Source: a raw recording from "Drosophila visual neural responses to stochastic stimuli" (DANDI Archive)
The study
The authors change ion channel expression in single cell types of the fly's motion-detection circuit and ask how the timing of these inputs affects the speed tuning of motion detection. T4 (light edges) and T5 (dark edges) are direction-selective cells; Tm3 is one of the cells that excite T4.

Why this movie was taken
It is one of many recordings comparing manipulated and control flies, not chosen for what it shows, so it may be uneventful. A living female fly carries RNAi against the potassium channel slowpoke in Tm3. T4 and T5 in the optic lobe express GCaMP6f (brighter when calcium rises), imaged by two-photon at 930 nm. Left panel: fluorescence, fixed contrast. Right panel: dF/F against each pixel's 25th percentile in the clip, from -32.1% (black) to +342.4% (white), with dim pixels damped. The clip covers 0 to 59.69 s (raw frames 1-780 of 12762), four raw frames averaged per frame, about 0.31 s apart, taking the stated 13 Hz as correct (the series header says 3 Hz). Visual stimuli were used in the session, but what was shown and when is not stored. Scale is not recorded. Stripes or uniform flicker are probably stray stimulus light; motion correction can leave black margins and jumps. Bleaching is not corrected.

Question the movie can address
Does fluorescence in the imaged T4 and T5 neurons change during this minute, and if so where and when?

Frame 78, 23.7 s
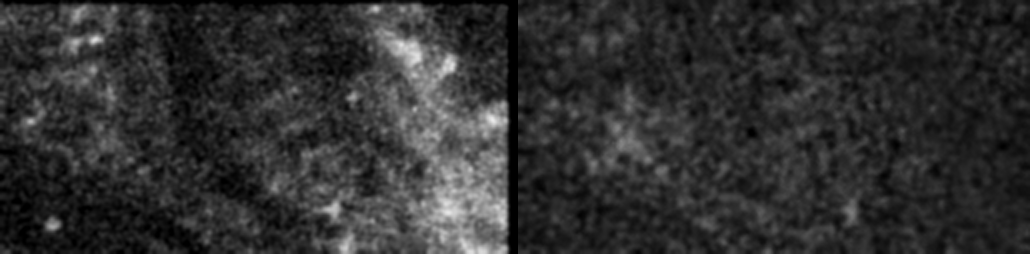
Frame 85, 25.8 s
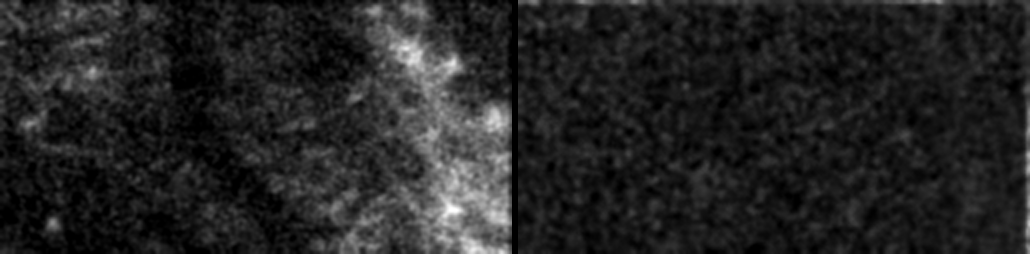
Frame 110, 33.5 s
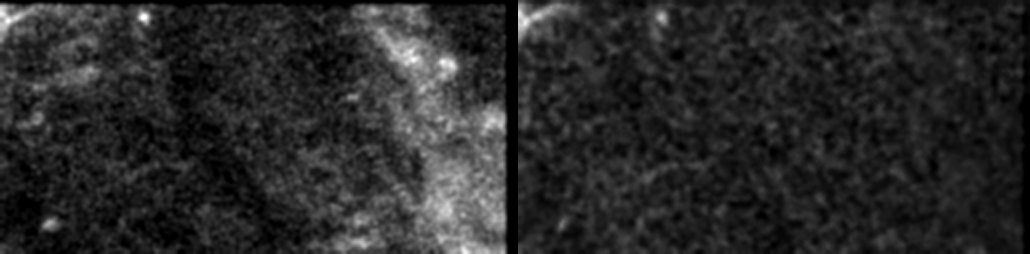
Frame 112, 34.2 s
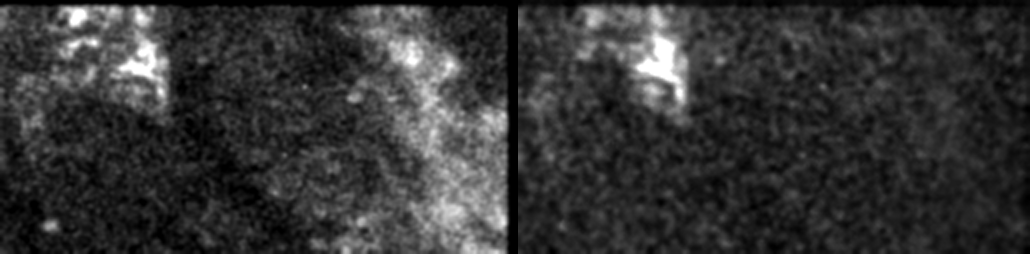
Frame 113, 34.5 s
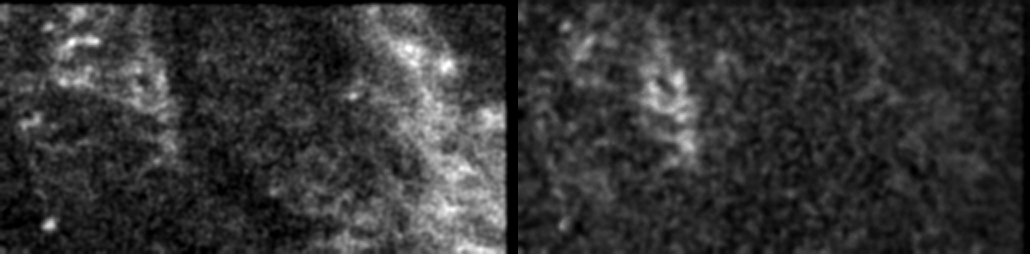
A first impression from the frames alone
One forked process keeps a raised calcium signal after both dark-phase waves, whichever way the wave ran. Seen: a forked profile stays above baseline at almost the same place at 23.7 and 25.5 s, and again at 47.7 and 49.2 s, with a trace at 51.1 s. Both periods follow waves that come as the background light falls (waves 2 and 4), and these two waves run in opposite directions. After the light-phase waves the nearby signal at 35.7 s lies at a different place and is gone by 37.2 s, and the partner at 59.1 s is lower by the next frame. The notes treat the two tails separately and do not connect them. Inference: this process may follow darkening or a slowly clearing calcium load more than direction. It could be a T5 dendrite with mixed inputs, a branch driven by more than one edge, or a cell with slower decay. A compact profile lingering near 60% at 24.3 to 25.2 s (Note 9) may be a second example. With only two dark-phase waves, polarity is confounded with chance.

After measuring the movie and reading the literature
Some fly motion-cell branches stay active after darkening
In one fly a small group of motion-cell branches kept a raised calcium signal for about two to four seconds after both of two darkenings of the scene but not after two brightenings, and lingering spots recurred at fixed places after both darkenings in three of five other flies, one of them a labelled control.

Untested first: the stimulus, the cells' identity and the synaptic cause. The clip holds only two dark sweeps per fly, and the source paper could not be read.

T4 and T5 cells are the fly's first direction-selective motion detectors, T4 for light edges and T5 for dark ones, and their signals are usually brief. A small forked group of processes across the dark gap from the main strip behaves differently. It lights up at about 23.1 and 47.4 s and stays raised for about 2-4 s, after 2 of 2 dark waves and 0 of 2 fully filmed light waves. The two late patterns match (r=0.90). With the surround subtracted the tail is about 5-10 quiet SDs over frames 77-86 and 13-20 over frames 157-162. Landmarks stay in focus and registration shifts are small.

Both tails follow falls in background light. The two dark sweeps run opposite ways, as do light sweeps 1 and 3, so direction alone does not explain the contrast. The light-phase partner at 59.1 s is a separate pair of puncta. Neighbours about as bright at peak clear within about three frames.

The other five movies share the wave timing. Same-site tails after both dark waves occur in 3 of 5: two more Tm3-slowpoke-RNAi flies and an Mi1-driver control. Over six movies, more than 5% of active pixels persist after 9 of 12 dark waves and 0 of 12 light waves. Matching peak heights and phase noise leaves the contrast in the four positive movies. Against it: two movies show one tail or none, one of them moving badly; in two flies late light responses swamp an early fixed window; and the control had few light-driven pixels and no confirmed reversal of the dark sweeps. The Tm3 manipulation is not needed for tails, but whether it changes them is unknown.

The likeliest account is known circuitry showing itself in single processes. Behind a dark edge the scene probably remains dark. Tm9, a major T5 input, carries sustained OFF signals while other Tm inputs are transient (PMC8371135, PMC7069908). T5 terminals also respond to full-field darkening (PMC13211874). Slow calcium clearance fits less well, and an edge still crossing a wide receptive field remains possible.

What is left as new is modest: seconds-long tails in individual labelled processes after darkening, for which I found no print report. Averaging of four raw frames could not create them. Averaging all repeats in the full recordings, sorted by polarity and direction, and showing static OFF flashes would settle it.

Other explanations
(1) Slowly clearing calcium or indicator in strongly driven branches, about 20%. For: after wave 2 the decline is roughly monotonic; tau about 2 s. Against: poor single-exponential fit; plateau and rise at frame 160; the left punctum (157%) clears in about 3 frames. The light-wave blips in the mask vanish at once, but may belong to other profiles, and the fork was never driven strongly by light, so polarity and load are not fully separated for it.
(2) Continuing stimulus: background light is still falling over about frames 70-90 and 148-162, so a wide field, or overlapping cells reached later, could be driven in turn; about 17%. For: second hump; the tail fades near the background floor. Against: light rises also last many frames and give few tails. Not testable without the stimulus log.
(3) Off-target labelled neuron with sustained OFF responses, about 6%. Not testable here.
(4) Focus, motion, stray light or baseline artefact, under 2% for the fork. Against: ring subtraction, stable landmarks, small static dark-minus-light difference at most sites (-0.4 to 1.3 SD). The before-peak control gave 0-25 pixels in dark waves and up to 68 in a light wave.
(5) Effect of slowpoke RNAi in Tm3: not needed, since an Mi1-driver control shows tails too. Size or rate differences between genotypes cannot be judged from one control, which is not the Tm3-driver control.
(6) Chance or spontaneous firing: a bottom-edge blob fires irregularly in the light, but the fork pattern recurs after dark waves and overlap beats the shift null in 4 of 6 movies.

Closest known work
Nearest: PMC8371135 (opened, passages). Tm9 gives sustained and Tm4 transient calcium responses to OFF flashes; Tm9 is a major T5 input and its receptive-field variability passes to T5. Same: sustained OFF drive to T5. Differs, and left as new: seconds-long tails in individual T4/T5-labelled processes after dark sweeps, few after light ones.
PMC7069908 (opened, passages): review; Tm9 low-pass with no step decay, Tm1, Tm2, Tm4 and CT1 band-pass. A mechanism, not the tail.
PMC13211874 (opened, passages): control T5 axon terminals respond to full-field OFF steps (Appendix mean about 0.32 dF/F). Same: non-motion OFF response. Differs: axon terminals, peak within 2 s, no tail duration in the passages read.
PMC6917495 (opened, passages): T5 voltage shows plateau-like depolarisation to long flashes on the leading side and rapid decay at offset. Differs: electrophysiology, bar flashes.
PMC5582866 (opened, passages): T4/T5 signals in lobula plate layers have direction selectivity near 0.8 for ON and OFF edges. Contrasts with a fork about equally bright in two opposite dark sweeps.

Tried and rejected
Focus or motion and stray-light offset (ring subtraction, high-pass, same-phase baseline): the tail survives both. Fixed windows in a check started later after light waves, a bias; repeated with matched offsets in a check. Main and control kept the contrast at +4 to +10 frames (88/0 and 150/0 pixels, both dark / both light), but rec_15982504 (164/147) and rec_15983335 (40/28) did not; they separate only at +6 to +11 (180/18 and 19/3). Individual light windows there are not empty: 392 and 589 pixels in rec_15982504 against 357 and 262 in dark. Peak-aligned ratios avoid this, and hold with phase-specific noise and matched peak height. Peak-time reversal between dark waves was confirmed in the main movie and in rec_15983335 (-0.47) and rec_15982787 (-0.84), not in the control or rec_15982504, with too few pixels in rec_15982841. Single-exponential clearance fits poorly. Not possible: averaging over all repeats.

Processing: four raw frames averaged (0.31 s) and 1 px smoothing blur the onset but cannot make a tail of several frames; traces use the fluorescence panel, not the dF/F display. The first-minute excerpt limits each fly to two dark waves. Imaging is one plane, so projection is not an issue.

